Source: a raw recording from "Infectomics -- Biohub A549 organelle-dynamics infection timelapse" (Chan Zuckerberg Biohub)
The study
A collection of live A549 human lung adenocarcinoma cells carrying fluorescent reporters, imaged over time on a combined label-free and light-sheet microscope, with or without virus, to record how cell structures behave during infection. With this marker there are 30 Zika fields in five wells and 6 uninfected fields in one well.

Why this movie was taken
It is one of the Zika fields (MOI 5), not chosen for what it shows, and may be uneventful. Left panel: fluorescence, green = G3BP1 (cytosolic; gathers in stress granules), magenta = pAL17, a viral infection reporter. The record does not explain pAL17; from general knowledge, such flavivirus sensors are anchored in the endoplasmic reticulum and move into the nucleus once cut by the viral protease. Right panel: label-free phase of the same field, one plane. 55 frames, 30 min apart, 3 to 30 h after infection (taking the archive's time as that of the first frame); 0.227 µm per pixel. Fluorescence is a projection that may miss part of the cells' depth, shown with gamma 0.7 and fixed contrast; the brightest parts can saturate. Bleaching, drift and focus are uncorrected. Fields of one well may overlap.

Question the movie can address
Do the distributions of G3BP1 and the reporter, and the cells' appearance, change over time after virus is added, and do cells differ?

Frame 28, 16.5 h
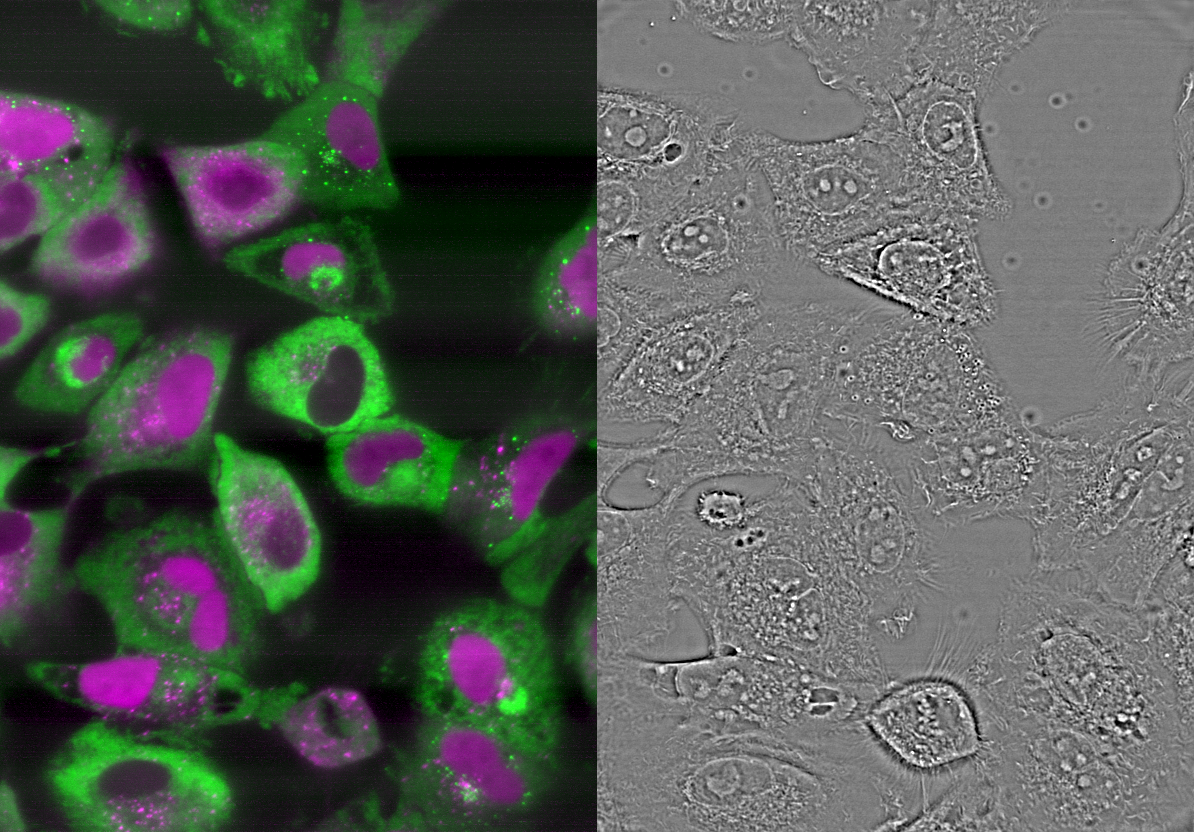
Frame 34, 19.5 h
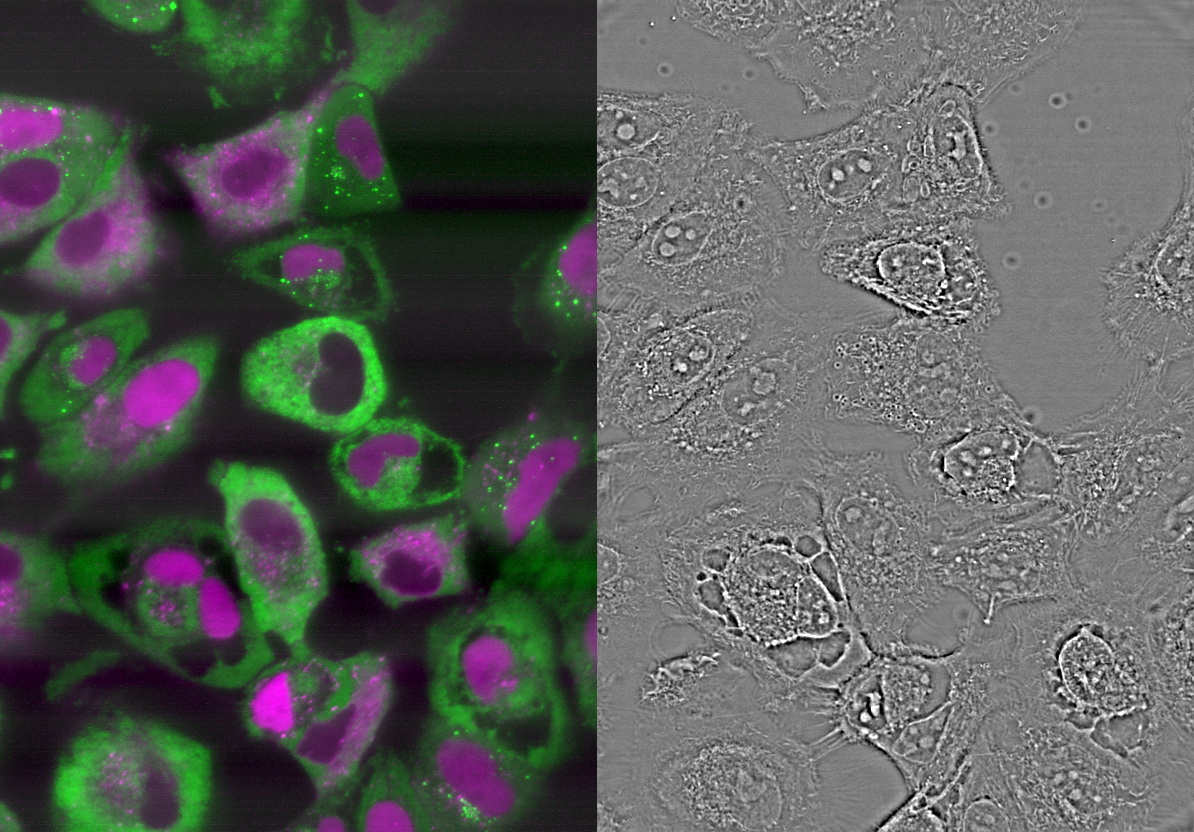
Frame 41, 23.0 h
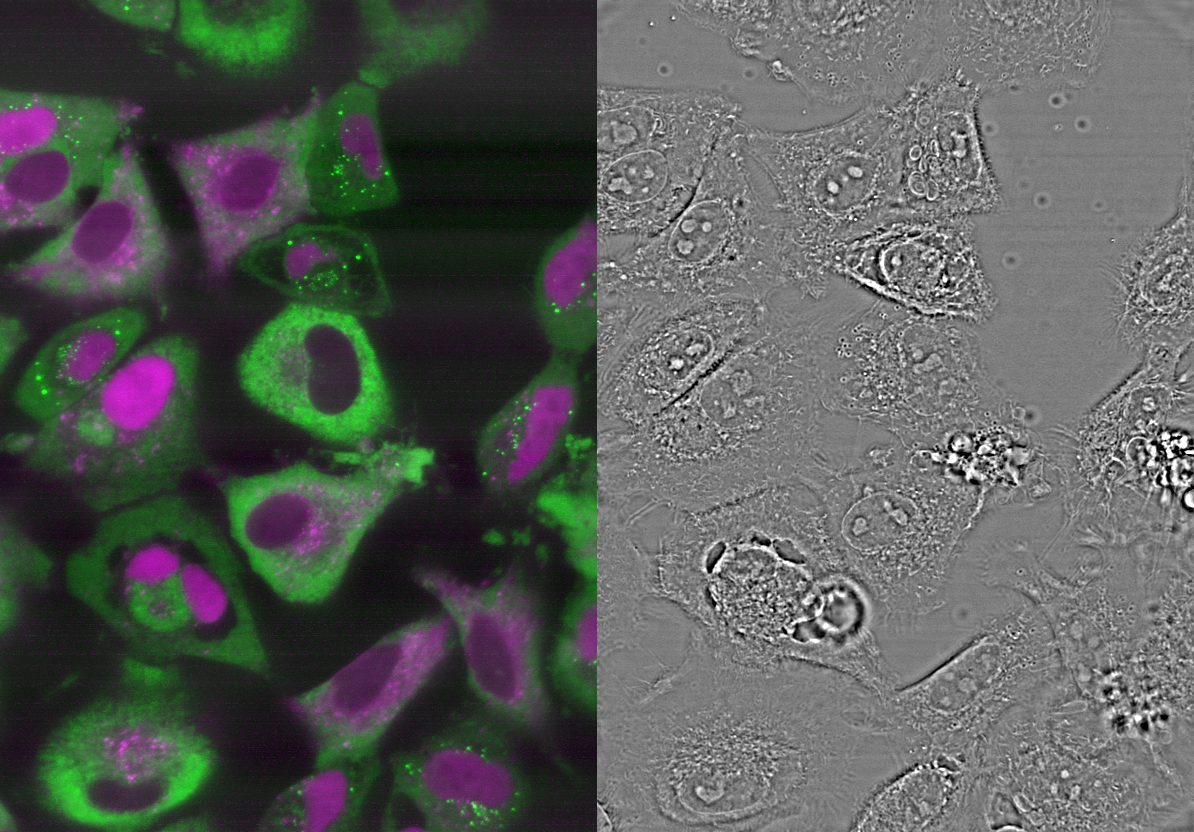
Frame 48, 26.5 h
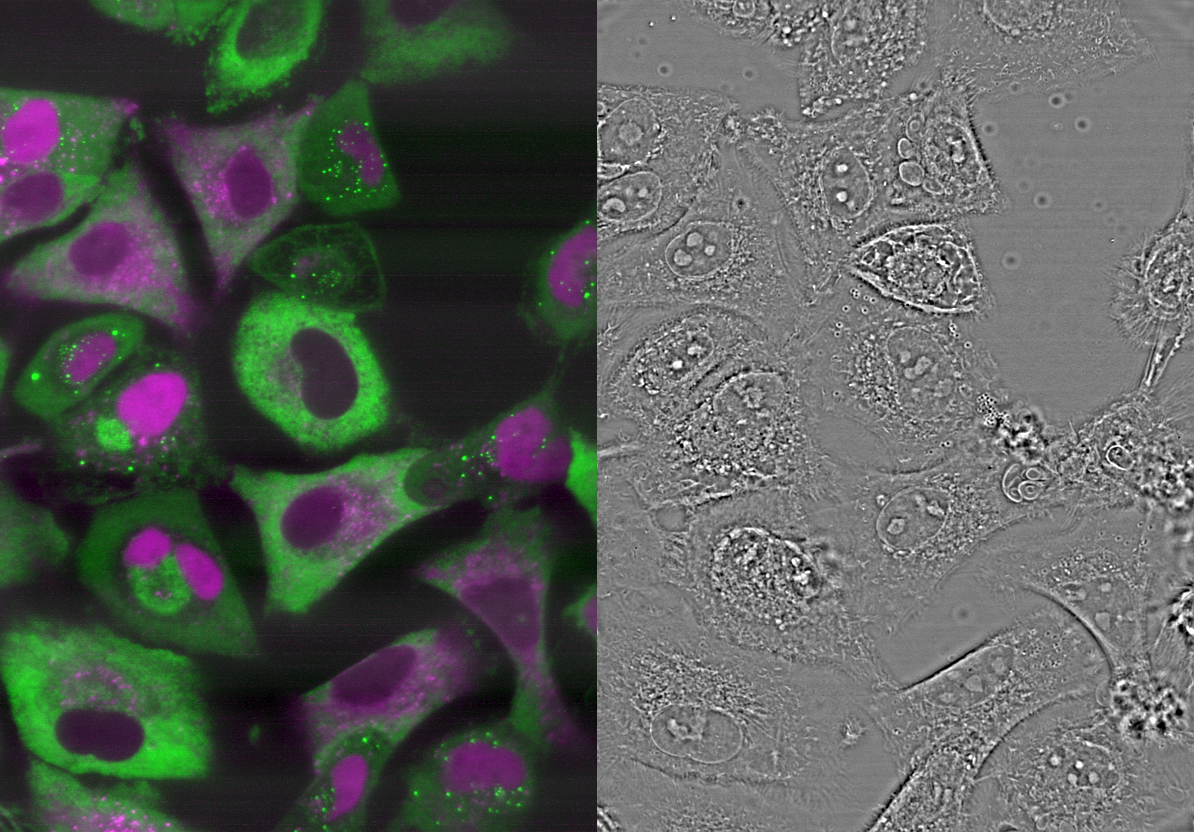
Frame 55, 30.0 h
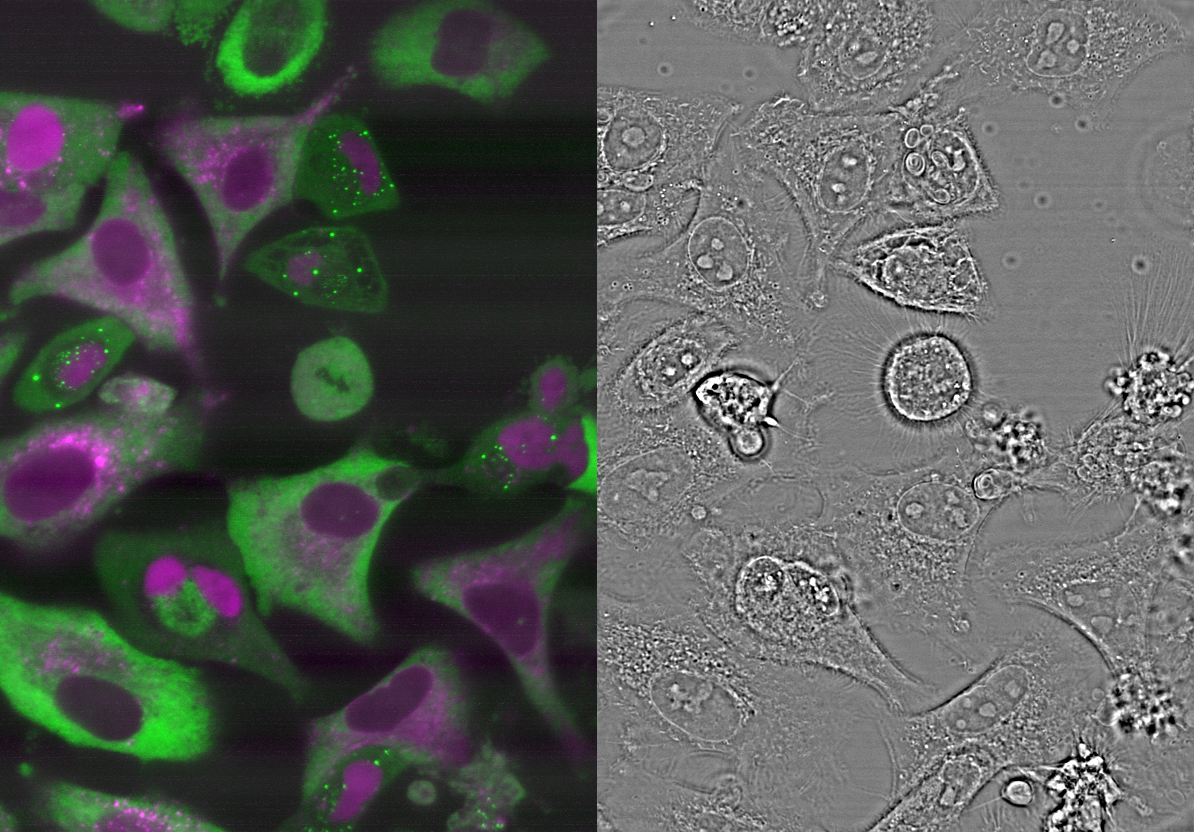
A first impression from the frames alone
A vacuolar moat isolates a core of nuclei and G3BP1-rich cytoplasm, then closes and leaves the core intact. From about 17.5 h G3BP1-excluding spaces form a ring around both nuclei plus the cytoplasm between them, rather than scattering through the cell. The ring widens by 19.5 to 23 h with thin strands crossing it, then closes by about 26.5 h. The enclosed cytoplasm becomes brighter in G3BP1 than the periphery, with a ring-like texture, and stays so at 30 h. The oval cell (12 to 14.5 h) and lower-right cell (18 to 19.5 h) open similar perinuclear rings, with different outcomes. The repeated geometry suggests a boundary, perhaps a cytoskeletal cage around replication membranes, where the cytoplasm parts. That the moat isolates the core physically is a guess.

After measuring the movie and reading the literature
Vacuoles ring the nucleus and its granular neighbour
In 9 of 12 vacuole-bearing Zika-infected cells picked out by eye, clear vacuoles opened around the nucleus together with the cytoplasm beside it rather than all through the cell; some rings closed again, and two such cells were still there at the end.

What cannot be tested here comes first. Membranes, cytoskeleton, viral RNA and fluid uptake are unlabelled, and fluorescence is a projection. The cause of the ring, the origin of its vacuoles and any isolation of the core are therefore open. My one automatic comparison failed: it found no more holes in this movie than in uninfected fields, only B6 clearly exceeding both controls, because it also marks gaps between crowded cells. Infected-versus-control rests on looking, unblinded, at sampled frames, with one control well.

The observation itself holds. In the binucleate cell, vacuoles form a beaded ring round both nuclei and the cytoplasm between them by 18 h, merge by 19.5 h and are essentially gone in phase by 25.5-27 h. Phase roughness and the fraction of angles with a deep G3BP1 dip rise at opening. The hole fraction, however, is near zero at f31-33, when the ring is clearest, and the dip measure does not fall at closure. A projection or averaging artefact is unlikely for the ring, since phase is a single plane, but whether it is a shell in depth is unknown.

I chose twelve vacuolated cells in four wells by eye. Nine show a ring or near-ring, two are one-sided and one is scattered. I saw none in two uninfected fields. In two cells the edge is visible before the vacuoles. The C5 cell is clearest: no vacuoles at f20, small ones along most of the edge at f21, a moat by f22. In other cells opening took about 0.5-1.5 h. Five rings closed or nearly so; two of those cells were seen to the end. The C5 ring narrowed just before death, so narrowing is not recovery.

G3BP1 in the core is ambiguous. Its ring texture precedes the moat, but core-to-periphery ratio already reaches 1.7 with the moat open, mostly through a dimmer periphery, and 2.0-2.8 after it has gone. This neither shows nor excludes a barrier.

The nearest paper opened describes Zika replication vesicles caged beside the nucleus in A549 cells, within a microtubule cage that includes the nucleus. That matches the outline in kind, but vacuoles simply filling looser outer cytoplasm would look similar. Zika vacuolation is established; Monel 2017 could not be opened. What may be new is onset at a visible edge in two cells and closure followed to the end in two.

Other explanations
1. Plain exclusion: swelling vacuoles occupy the looser cytoplasm outside a packed centre, no special boundary. Fits outward growth and the visible edge; 35-40%, not excluded.
2. Random vacuoles seen as a ring in projection: unlikely for the ring cells, since phase is one plane and the nuclei stay clear; 10%. Three of 12 cells are one-sided or scattered, so the geometry is not universal.
3. Macropinosome-derived vacuoles gathering inward: no inward movement seen, but 30-min sampling is coarse and no fluid marker exists; 20%.
4. Moat as barrier holding G3BP1 in the core: texture precedes the moat, against it as the sole cause; but the ratio rises to 1.7 while the moat is open, and the C5 core brightens at f22-26 with its moat open, for it. 20%; retention by something in the core is at least as simple, also untested.
5. Culture or light stress: none seen in two fields of D6; 5-10% with one control well.
6. Focus, height or overlying debris (dead material over the edge f35-43): cannot make the earlier ring, could affect the f39-40 step.

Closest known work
Nearest opened: PMC13288479 (passages). Zika in A549: replication vesicles cluster beside the nucleus, vimentin-caged, and a microtubule cage surrounds vesicles and nucleus together. Same: cell type and an enclosed nucleus-plus-zone outline. Differs: fixed cells; no vacuole ring in the passages returned.
PMC6971992 (passages): review; time-lapse and EM showed ER-derived vacuoles ending in paraptosis-like death, citing Monel 2017. Same: live Zika vacuolation. Geometry not described there.
PMC7508361 (passages): Zika vacuolation in myoblasts; no ring in passages.
PMC12968617 (passages): DENV/ZIKV vimentin cage; no moat in passages.
PMC10754076 (opened, search words had no match) and PMC13517270 (passages): perinuclear replication compartments; no vacuole ring found.
PMC6613768 (passages): Zika redistributes stress granule proteins. PMC10830107: abstract only.
Not available: Monel 2017, PMC5470047, the decisive one for priority; Cortese 2017, PMC5340982, recalled only.
Left as possibly new: ring onset at a visible edge, and closure followed to the end in 2 cells.

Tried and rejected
Automatic vacuole detector, totals over 11 frames: main 62 holes/1159 um2, C6 84/1748, C5 97/2173, B6 215/4695, controls 95/1483 and 116/1739. It marks gaps between crowded cells as well as moats; the main movie falls below both controls and only B6 clearly exceeds them. This came out against a measurable infected/control difference; the comparison therefore rests on my eye.
Radial dip: shows opening, not closure. Annulus hole fraction: nearly blind to the ring at f31-33. Core segmentation before f28 merged reporter puncta with nuclei.
Withdrawn from my first version: that G3BP1 rises mainly on closure; that the barrier idea is excluded by timing; that ring onset is almost synchronous in general.

